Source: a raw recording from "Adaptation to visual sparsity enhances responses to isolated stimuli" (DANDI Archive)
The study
The authors image genetically targeted motion-vision neurons in the optic lobe of living, head-fixed Drosophila while the fly views light and dark patterns, and ask whether and how these neurons adapt to stimulus sparsity, that is, whether contrast changes are rare and isolated or dense.

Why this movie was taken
It is one of many recordings across cell types and flies, not chosen for what it shows; it may be uneventful. Tm3 neurons (ON-pathway medulla cells) of a female, 2-7 days old, express GCaMP6f (brighter = more calcium; UAS-GC6f/+; Tm3/+). One two-photon plane, 930 nm excitation. Top: fluorescence, background-subtracted. Bottom: difference from each pixel's median in this clip (grey none, white brighter, black dimmer). One minute, starting 1.0 min into a 15 min recording; 195 frames, each averaging 4 raw frames, about 0.31 s apart at the stated 13 frames/s (the file also carries a conflicting rate of 3). Smoothed, fixed contrast; no bleaching correction by the movie makers. Stimulus identity and timing, and scale, are not recorded. Speckle is photon noise; paired black and white edges may be tissue motion; faint stripes may be stray stimulus light. The view may be rotated or mirrored.

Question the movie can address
Does Tm3 calcium signal change during this minute, and if so where, when and in which direction?

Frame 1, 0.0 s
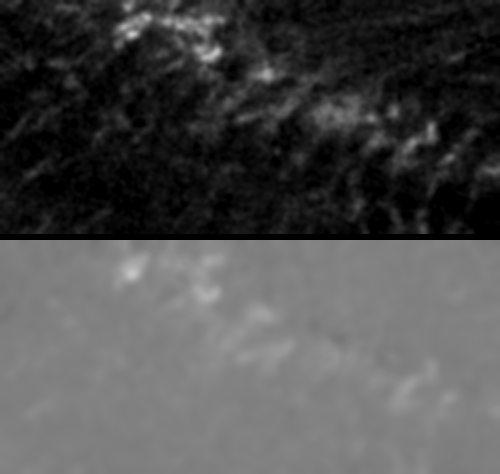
Tm3 neurons carry light-increment signals across the fly's medulla, with one or more cells per visual column, each sending a neurite through several layers and on to the lobula. From other work, brightening hyperpolarises L1, which releases less inhibitory glutamate, but Tm3 survives cell-type-specific loss of GluClα and GABA receptors also shape its response, so its ON signal is built at several synapses (PMC6845231). Tm3 then depolarises, calcium enters through voltage-gated channels, and its probably cholinergic output helps drive the direction-selective T4 cells (PMC5435463). GCaMP6f reports that calcium with a lag and smooths fast events. The experiment asks whether these responses depend on how sparse recent contrast changes have been.

Here the Tm3 arbors form a broken oblique band of bright clumps, probably neighbouring columns' branches within one medulla layer, with fainter slanted neurites beside it that probably link layers. Cell bodies cannot be identified, and the layer is uncertain.

The minute opens with calcium above its median at several separate sites along the band, most strongly in two clumps at one end. The broad, diffuse patch farther along is bright yet barely above its own median, so the excess does not simply follow resting brightness. Uniform bleaching therefore explains it poorly, and local activity, perhaps columns seeing light, fits better. Slight tissue displacement could contribute, and one frame cannot show whether calcium is rising or falling.

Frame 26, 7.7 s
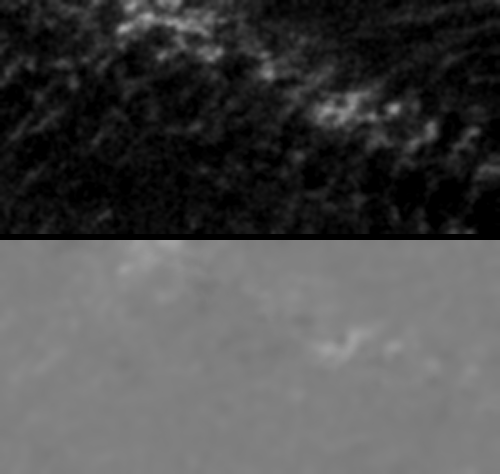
Tm3 calcium probably fluctuates locally over seconds, though a change in which branches lie in focus could explain part of this. The broad patch, near its median at the start, brightens into a cluster of distinct spots by 1.2 s. An elongated spot farther along the band gains most, reaching about two and a half times its median, while a compact terminal-like spot between them flickers and is strongest, near twice its median, at 3.1 to 3.4 s. All then fade, and by 6.5 s parts of the band sit below their medians. At 7.7 s the patch, the compact spot and one of the clumps that led at the start recover weakly. A reversible rise argues against bleaching, and differing timing between sites fits columns receiving different light changes, with GCaMP6f decay stretching each response.

However, the patch looks granular when bright and diffuse when dim, and the slanted neurites beside it fade as it sharpens. That exchange suggests the brain shifts in depth, so displacement deserves more weight than I gave it. Without stimulus timing, neither evoked responses nor adaptation can be identified.

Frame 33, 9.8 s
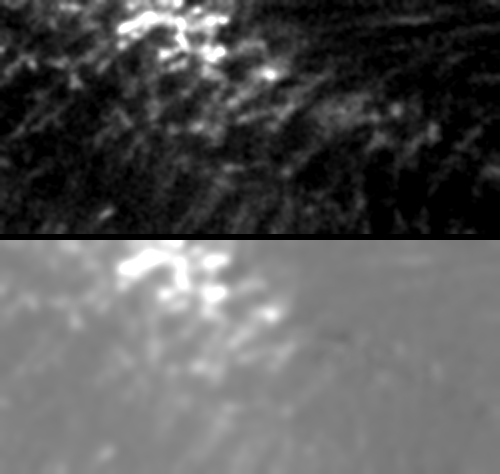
Tm3 calcium now rises strongly in a group of neighbouring columns, the clearest activity so far. The broad patch is still raised at 8.0 s and back near its median by 8.6 s, as the bead beside it climbs to an early peak around 9 s. Arbors beyond the first end brighten from 8.6 s, reach almost four times their median at 9.5 s and weaken by 9.8 s, just as the clumps between them and the bead flare, one elongated branch leading the rest by about 0.3 s. Apart from the bead's early rise, calcium therefore climbs in order inward along the band, as it would if neighbouring columns saw a light increment one after another.

Slanted neurites beneath the flaring clumps brighten with them, so calcium probably rises across several layers of the same cells. The branches hold their positions and the gain is broad, with little matching loss, so displacement, which I weighted more heavily before, cannot explain most of this event. Spontaneous activity remains possible without stimulus timing.

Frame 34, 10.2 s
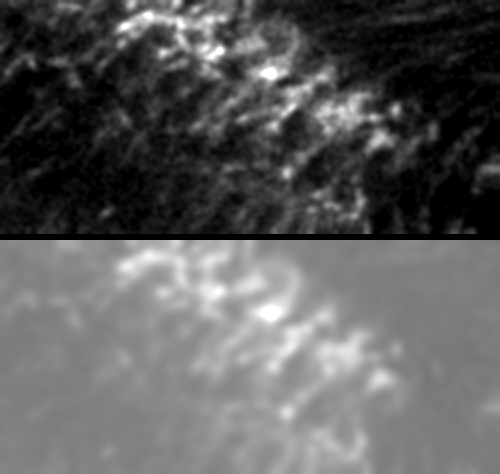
Activity in the Tm3 array passes to neighbouring columns within about 0.3 s. The clumps that flared at 9.8 s are already losing calcium, along with the neurites beneath them. The bead rises again, and the branches and broad patch farther along the band brighten together. Retinotopic columns meeting a light increment one after another, perhaps at a moving edge, would produce this handover, as could independent flicker; spread from cell to cell is a less likely guess.

Beneath the patch, a slanted neurite with a terminal-like spot and a separate group of deeper arbors brighten too. Tm3 is known to arborise in several medulla layers, so these are probably deeper branches of the same or neighbouring columns, carrying calcium near the sites where Tm3 drives T4.

The patch turns granular again, but this time the adjacent slanted neurites brighten with it, which weakens the depth-shift explanation I favoured at 7.7 s. Without stimulus timing, a visual cause remains unproven.

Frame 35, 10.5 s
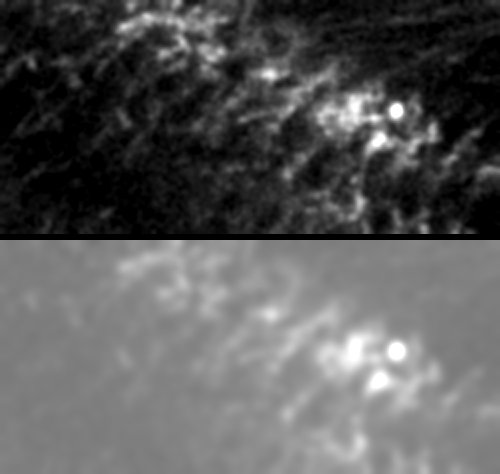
Tm3 activity takes another step along the array, in the same direction as the last two. The clumps that flared at 9.8 s keep fading, and the bead and slanted branches that peaked at 10.2 s have dropped but remain above their medians, as GCaMP6f's slow decay would produce. Calcium now peaks in the far half of the broad patch, the clump beside it and a compact, terminal-like spot that goes from modest to very bright within about 0.3 s, while arbors beyond begin to rise.

The deeper arbors shift the same way: their near side and the slanted neurite's terminal-like spot dim, the far side holds, and fainter branches beyond brighten. Matching shifts at both depths suggest whole columns are recruited in turn.

This order continues the one that began beyond the first end at 9.5 s, and fits a light edge crossing retinotopic columns better than independent flicker. Structures hold position, so displacement explains little, but without stimulus timing the cause remains inferred.

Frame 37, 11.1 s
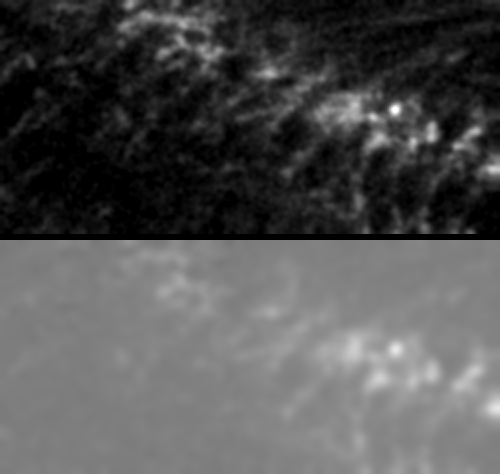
The wave of Tm3 activity moves on to the last columns at the far end of the imaged band, as expected of a light edge crossing the retinotopic array. By 10.8 s the broad patch and the clump beside it have lost much of their excess calcium, while an elongated spot and slanted branches beyond them rise. By 11.1 s the elongated spot has eased, the branches hold, and the outermost arbor is still climbing. The clumps that flared first sit only slightly above their medians.

The fall is uneven: the patch drops mostly within 0.3 s and then steadies, whereas the compact terminal-like spot stays very bright at 10.8 s before shrinking. Calcium clearance, GCaMP6f unbinding and possibly continuing input probably all shape these decays.

The deeper arbors mostly dim, with one farther branch holding briefly, so they support recruitment of whole columns less clearly than at 10.5 s. One passage cannot reveal adaptation, and a visual cause is still inferred.

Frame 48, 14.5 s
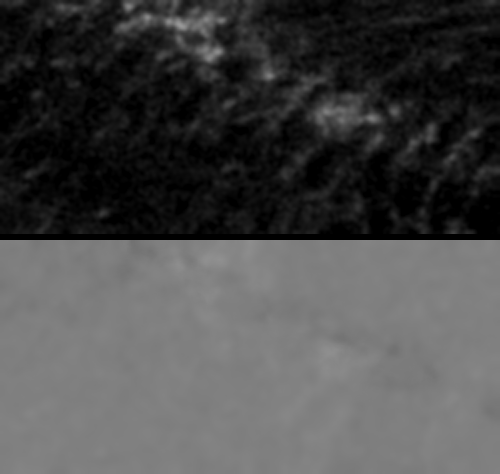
The Tm3 columns recruited by the wave shed most of their extra calcium within about 0.6 s and mostly lie close to their medians by 12.3 s. Each site loses half its gain roughly 0.3 to 0.8 s after its own peak. The outermost arbor and far slanted branches fall fastest, though the arbor keeps a small remainder; the broad patch and the compact terminal-like spot take longer, about 0.6 and 0.75 s. Once the light increment has passed, input probably stops, and calcium extrusion plus GCaMP6f unbinding bring the signal down, so the continuing input I allowed for at 11.1 s cannot have lasted long.

A weaker rise follows at 12.6 to 13.2 s, at the clumps at the band's first end and in the patch with its neighbouring spots, without the earlier column-by-column order. Fine branches also look sharper then than at 12.3 s, so a focus change may contribute. By 13.8 s one first-end clump peaks as the patch fades, which favours some local activity. At 14.5 s the array is quiet, with the terminal-like spot somewhat below its median; that dip alone does not demonstrate inhibition or adaptation.

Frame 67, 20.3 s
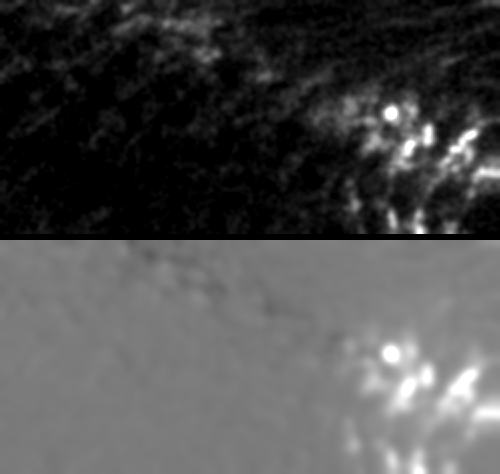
A second strong burst of Tm3 calcium begins in the far columns, after several seconds of quiet. From 15.4 to 18.5 s much of the band sits below its median, the patch and far spots by about 25 to 60%. Weaker excitatory drive or more inhibition from L1 in darkness could lower calcium there, but so could focus drift. A slight brightening of first-end neurites at 17.2 s is gone by 18.5 s.

At 20.0 s the far slanted branches and the outermost arbor flare first, with the farthest deeper branches, while the compact terminal-like spot is still near its median. By 20.3 s that spot, the elongated spot and the clumps between have flared too, but only the far part of the broad patch rises. The deeper arbors follow, again supporting recruitment of whole columns. The tissue shifts too little to supply such gains.

These columns came last in the earlier wave, yet now the outermost lead and the bead and first-end clumps are dim. An edge entering from the opposite side fits this start, though a local flash remains possible. The outermost arbor gains about twice as much as in the first wave; a brighter stimulus, the reversed direction or the preceding quiet could each explain that, so it does not show adaptation.

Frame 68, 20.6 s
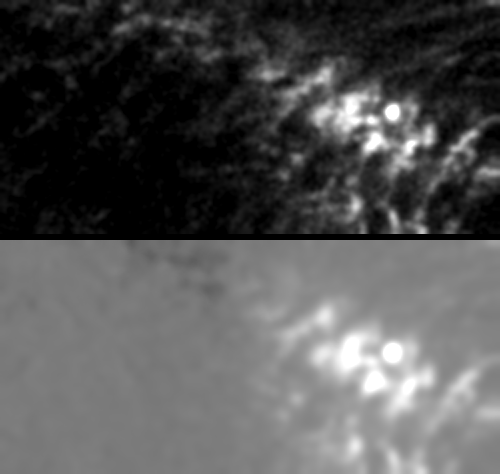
Tm3 activity now travels back along the array, opposite to the first wave, which supports an edge entering from the other side over the local flash I left open at 20.3 s. Within about 0.3 s the outermost arbor and slanted branches lose much of their calcium signal, and the elongated spot eases. The broad patch and the clump beside it flare, slanted branches beyond them light up, and the bead begins to rise. The activity has not reached the first-end clumps, which were near their medians at 20.0 s and now lie about a third or more below them. Inhibition from the active neighbours or a darker region ahead of the edge could lower them, though the tissue shift may exaggerate the dip.

The deeper arbors shift the same way: the far ones dim while the slanted neurite's terminal-like spot and fine branches nearby brighten, again suggesting whole columns are recruited in turn.

That the same columns respond in either order fits other work, where T4 computes direction from inputs that are not themselves direction selective (PMC6917495). The compact terminal-like spot stays very bright, through continuing input or slow GCaMP6f decay. The stimulus itself remains inferred.

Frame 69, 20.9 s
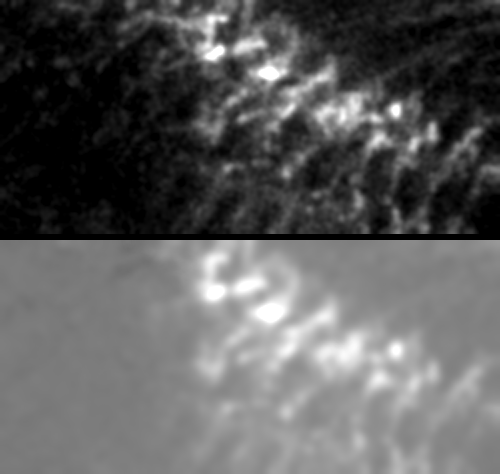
The returning wave of Tm3 activity reaches the columns at the band's first end, continuing the reverse order. The clumps there, well below their medians at 20.6 s, flare to very bright within about 0.3 s. The bead goes from a weak rise to a peak, and slanted neurites beneath both brighten, again suggesting calcium rises across layers of the same cells. Behind them, the broad patch, its neighbouring clump and the far branches fade, and the compact terminal-like spot shrinks as input probably ends and calcium clears.

The deeper arbors follow: the far ones dim while faint neurites on the first-end side appear. Structures shift slightly together, but far too little to make dim clumps flare.

The rise travels from the patch to the nearer first-end clumps in roughly 0.4 s, about as fast as it crossed the same columns in the other direction, as edges of similar speed would produce, though sampling is coarse. Arbors beyond the clumps still sit near or slightly below median, so the wave may have farther to go.

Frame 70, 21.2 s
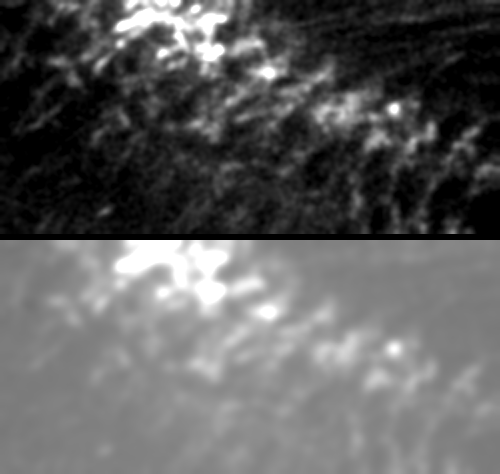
The returning wave of Tm3 activity runs on past the first-end clumps, as suspected at 20.9 s. Arbors beyond them, slightly below their medians 0.3 s ago, now flare to the display limit as a connected mass of branches, and fainter neurites farther out begin to rise. Arbors on this side brightened before the clumps in the first wave and now follow them, so the reversed order extends over the longer stretch of columns that an edge crossing the other way would recruit.

Behind the front, the bead, the slanted branches and the broad patch lose calcium signal, while the compact terminal-like spot dims only a little, so its decay is probably slower or its input lasts longer. Most deeper arbors fade too, but fine branches and a small isolated spot appear on the newly active side, probably deeper parts of the columns just recruited.

Structures behind the front shift only slightly, so displacement cannot produce this flare. Saturation prevents judging whether these columns respond more strongly than the others.

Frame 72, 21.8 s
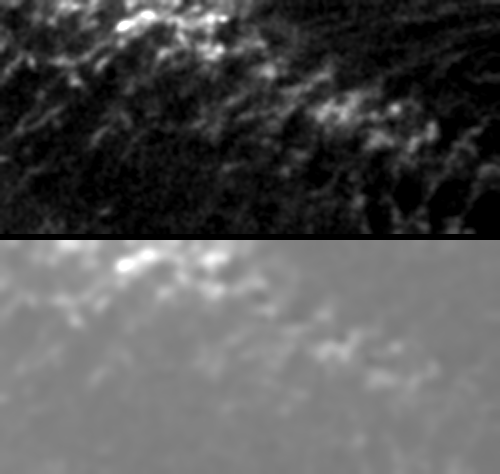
The returning wave of Tm3 activity reaches the last columns in view and then dies away, as expected if a light edge leaves the part of visual space these cells sample. At 21.5 s the fainter neurites beyond the first-end arbors brighten to their peak, along with slanted branches deep to them, while the bead, most first-end clumps and the deeper arbors behind lose calcium signal. By 21.8 s these last-recruited neurites are fading too, and no new group takes over.

One elongated branch stays saturated at 21.5 s and keeps two bright spots at 21.8 s, while much of the connected arbor mass drops below the display limit. The branch lies farther along the wave's path and reaches its highest level one step later than most clumps, so later recruitment explains its persistence at least as well as slower clearance. The broad patch holds a modest, granular excess, to which sharper focus may contribute. The compact terminal-like spot has lost most of its gain and stands about half above its median, so the prolonged input I allowed for at 21.2 s was brief at most.

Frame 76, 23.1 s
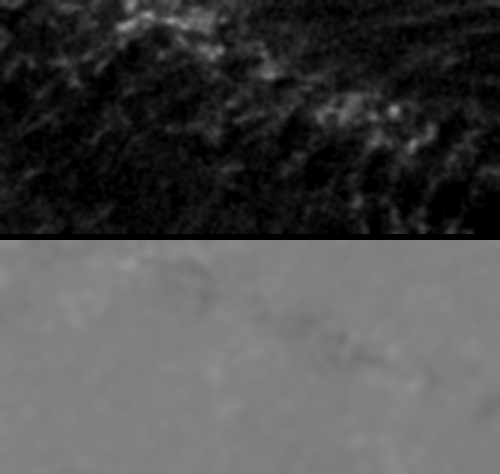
The Tm3 array returns to rest after the returning wave, shedding nearly all its extra calcium within about 1 s, with no new group of columns recruited. Drive has probably ended, leaving calcium extrusion and GCaMP6f unbinding to set the pace. The elongated branch fades steadily from 21.8 s, its outer spot leaving only a trace by 23.1 s, and the nearby first-end clumps and the outermost neurites fall on similar courses. All lose about half their gain in roughly 0.4 to 0.8 s, so the branch shows no distinctly slower clearance, though saturation hides its true peak.

From 22.2 s, slight dips appear between the bead and the broad patch, then within the patch beside small bright edges. That pairing points to a small tissue shift more than to inhibition, and probably explains part of the patch's remaining excess. The patch and compact terminal-like spot remain visible near their medians, so their brightness now mostly reflects resting fluorescence.

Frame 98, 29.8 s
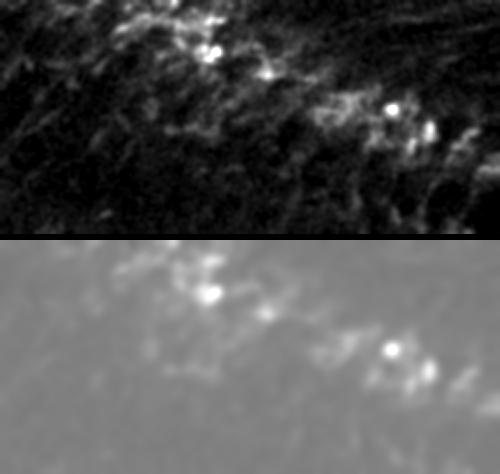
Tm3 neurons along most of the band now raise calcium together, unlike the earlier waves, in which activity passed from one end to the other. By 29.8 s a first-end clump, the bead, the compact terminal-like spot and the elongated spot are all bright, with weaker gains in the broad patch and outermost arbor. These sites rise within a single step of about 0.3 s, while arbors beyond the first end have barely begun. Light reaching many columns almost at once, from a flash or an edge oriented to cross them together, would explain this. Faint deeper branches brighten too, mainly beneath the first-end clumps.

The array is quiet until 24.3 s, then shows shifting excess. The patch rises from 25.5 s, and the elongated first-end branch more than doubles at 25.8 to 26.2 s, enough to saturate part of it, then eases. The patch, slanted branches and the clump beside the patch follow at 27.1 to 27.7 s, and the nearer first-end clumps at 28.6 to 29.2 s. The patch is diffuse when dim and granular at 29.8 s as those slanted branches dim, so focus probably contributes. It cannot readily explain the compact spot, which was in view but dim at 23.1 s.

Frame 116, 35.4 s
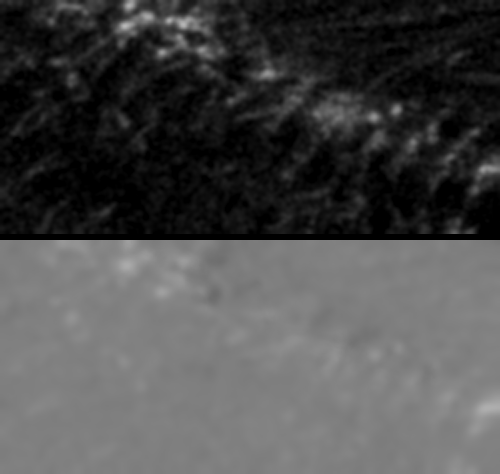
The Tm3 array loses much of its shared calcium rise within about 1 s, then stays active for several seconds without the ordered recruitment of the two waves. Arbors beyond the first end peak at 30.2 s, one step after the rest, and by 30.8 s one first-end clump, the bead and the compact terminal-like spot have dropped sharply, as expected if a brief common drive ended and calcium was cleared. A low excess persists in the patch and slanted branches, the far spots rise again at 31.4 s, and both ends brighten: the outermost arbor reaches about four times its median at 32.6 to 33.5 s, and a first-end branch is strongest at 33.5 s. The outermost arbor thus matches or exceeds its gain in the first wave, so its columns probably receive substantial renewed input, visual or spontaneous, that outlasts simple decay.

Focus likely contributes too: the patch turns diffuse as its slanted neurites reappear, and the compact spot nearly vanishes at 34.5 s while its neighbours stay raised, then returns. By 35.4 s most columns are near their medians, but the outermost arbor is still more than double its own. Paired bright and dark edges in the first-end clumps suggest slight tissue shift, not inhibition.

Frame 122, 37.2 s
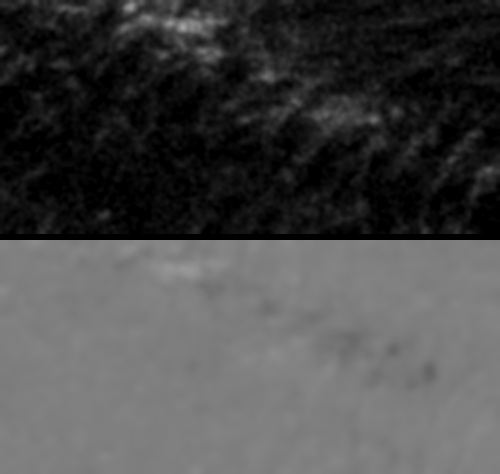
The Tm3 array settles into its second clear lull, with excess calcium draining from both ends and no new columns recruited. The outermost arbor loses most of its excess within about 0.6 s, and the first-end arbors fade more gradually, as expected if the renewed input I inferred at 35.4 s has stopped. The patch's small excess lasts until about 36.0 s.

From 36.3 s the compact terminal-like spot, the elongated spot and then much of the patch sit below their medians, the spots by about half at 37.2 s and the patch by about a quarter, much as the band did from 15.4 to 18.5 s. These sites have been repeatedly active, so their medians probably lie above true rest, and the dips may simply be calcium returning to baseline. Stronger L1 inhibition in darkness, focus drift or slow bleaching could add to them; none shows adaptation.

A first-end clump still looks brighter at 37.2 s, but its branches are smeared sideways with dim edges nearby, so tissue movement explains it at least as well as activity.

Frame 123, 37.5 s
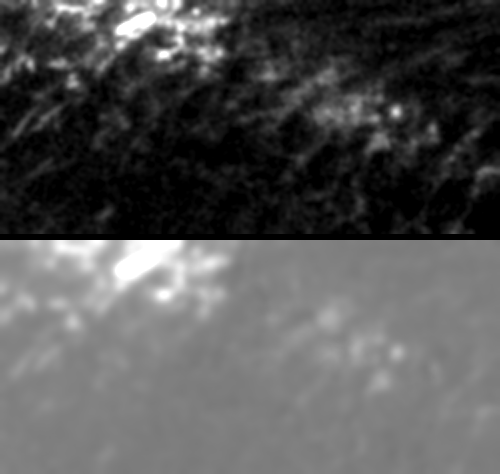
A third strong burst of Tm3 calcium begins at the band's first end, ending the lull within about 0.3 s. The elongated branch goes from near its median to the display limit, while the connected arbors around it, a compact spot among the neighbouring clumps and the outer neurites brighten too. Slanted neurites deep to them rise more weakly, so calcium probably climbs across layers of the same columns. A light increment in their part of visual space would explain so abrupt a start. Tissue moves and branches sharpen, but that cannot supply a gain this large.

The bead stays near its median, while the broad patch and compact terminal-like spot rise modestly from their dips. That gap argues against one uniform flash; the far gain may be weak separate input, helped by sharper focus as the patch turns granular.

Starting here resembles the first wave, but only recruitment of the bead and then the patch would show that direction. Saturation again hides any adaptation in response size.

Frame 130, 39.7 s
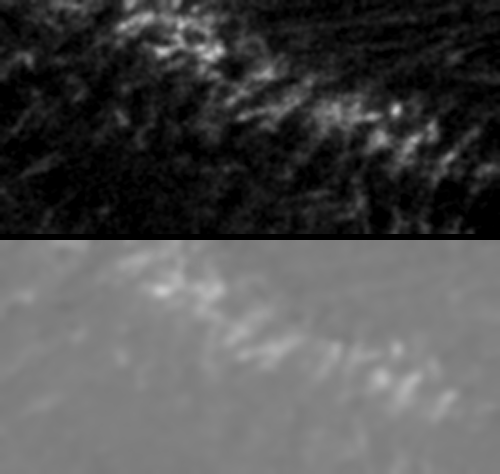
The third burst of Tm3 calcium reaches the far columns without the ordered handover of the first wave, so the similarity I noted at 37.5 s does not hold. At 37.8 s the first-end clumps are still climbing as the compact terminal-like spot, elongated spot and far slanted branches flare. Slanted branches between the bead and the broad patch peak only at 38.2 s, when both ends are already fading. Deeper arbors follow the same order, far ones first and middle ones next, again suggesting whole columns. Light increments reaching both ends before the middle, perhaps from two edges or a patterned flash, would fit better than one edge.

The far spots and patch lose most of their excess by 38.8 s, but the elongated branch, the neurites beyond it and the middle slanted branches stay at about twice their medians or more at 39.1 s, well over a second after peaking. The neurites halved their gain in about 0.4 s after the returning wave, so clearance alone should not hold them up, and continuing input is likely. A further rise follows at 39.4 s in the clumps and far spots, so local renewed input is likely there too, although the patch's changing sharpness suggests focus contributes.

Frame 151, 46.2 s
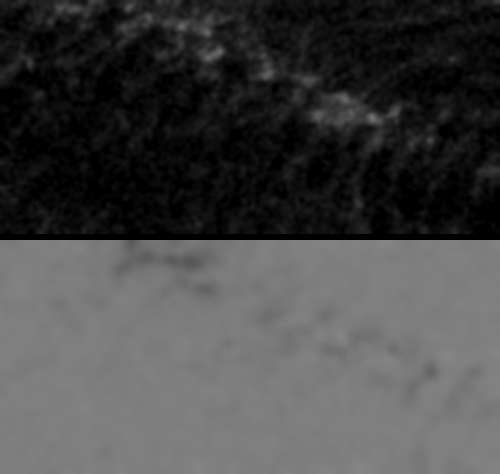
Tm3 columns along the whole band share one more moderate calcium rise, then fall quiet. At 39.7 s the excess spans both ends, the middle branches and faint deeper arbors, so the rise I called local and weak at 39.4 s is better read as widespread, like that at 29.8 s. Light reaching many columns nearly together would explain it. Most of the excess is gone by 40.6 s, and by 41.8 s the band sits slightly below its medians, probably because drive ended and calcium was cleared.

One small exception interrupts the lull: at 43.1 s the compact terminal-like spot and the clump beside the patch brighten while the rest stay near or below median, and both fade by 44.0 s. Weak local input fits, though a focus change could contribute.

By 46.2 s the dips are strongest in the first-end arbors. Calcium returning to true rest, L1 inhibition, focus drift or bleaching could each lower them; adaptation cannot be inferred.

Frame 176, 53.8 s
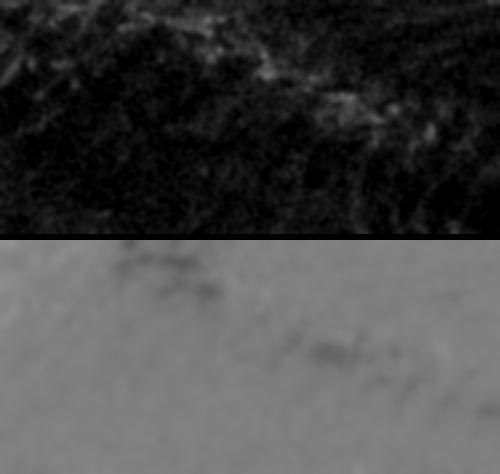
Tm3 neurons stay in their longest lull of the minute, with no wave or shared burst at any moment from 46.2 to 53.8 s, probably because their columns receive little light-increment drive. The first-end clumps remain below their medians almost throughout, the inner arbors by up to about 65%, and the patch's dip deepens to about 40% near 52 s. The dips have lasted far longer than the roughly 1 s decays after bursts, so they are a sustained low state, not calcium still being cleared. The bead dips as well, by about 30%. The first-end arbors lie well below their level in the lull of 15.4 to 18.5 s, whereas the patch and far spots do not, so uniform bleaching alone fits poorly. Medians raised by earlier activity, steady L1 inhibition in darkness, or focus drift remain possible; the fine branch pattern now matches the rest of the minute less well, which favours some drift.

Small exceptions do not spread into a wave: first-end branches lift briefly at 48.6 s, the outermost arbor at 51.4 s, and the bead and elongated spot at 53.5 s. By 53.8 s slanted neurites beyond the first end brighten faintly, which could be weak local input or a focus change. Silence without known stimulus timing cannot show adaptation.

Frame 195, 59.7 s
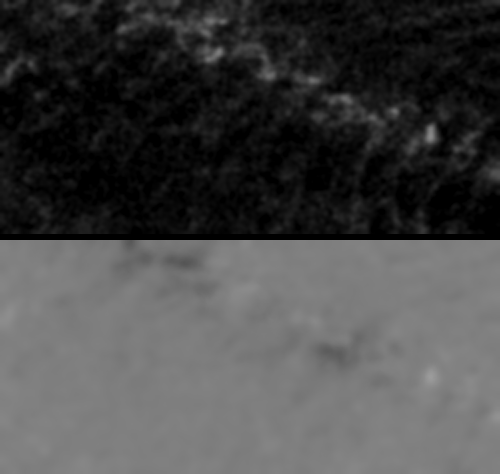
Tm3 neurons in the far and middle array briefly break the lull, then return to their low state. The compact terminal-like spot and the elongated spot rise about a third above their medians by 55.1 to 55.4 s. At 55.7 s branches near the bead and the nearest first-end clump gain calcium as those far spots fade, and the broad patch climbs from its dip to about its median. Weak light increments reaching far and then middle columns could produce this, but the changes are too small and brief to call a wave. Most of the excess is gone by 56.6 s. Dim edges persist beside the brightened first-end clump, so tissue shift may exaggerate the gain there.

The dips in the outer first-end arbors persist almost throughout, and those in the patch return, so the low state is reversible at least in the patch, which bleaching alone would not allow. A brief lift near the bead at 59.1 s does not spread. At 59.7 s the elongated spot among the far columns brightens, with the outermost arbor back at its median. This may be weak local input or the start of another burst; the clip ends too soon to tell. The minute shows repeated calcium rises, but cannot show adaptation without stimulus timing.

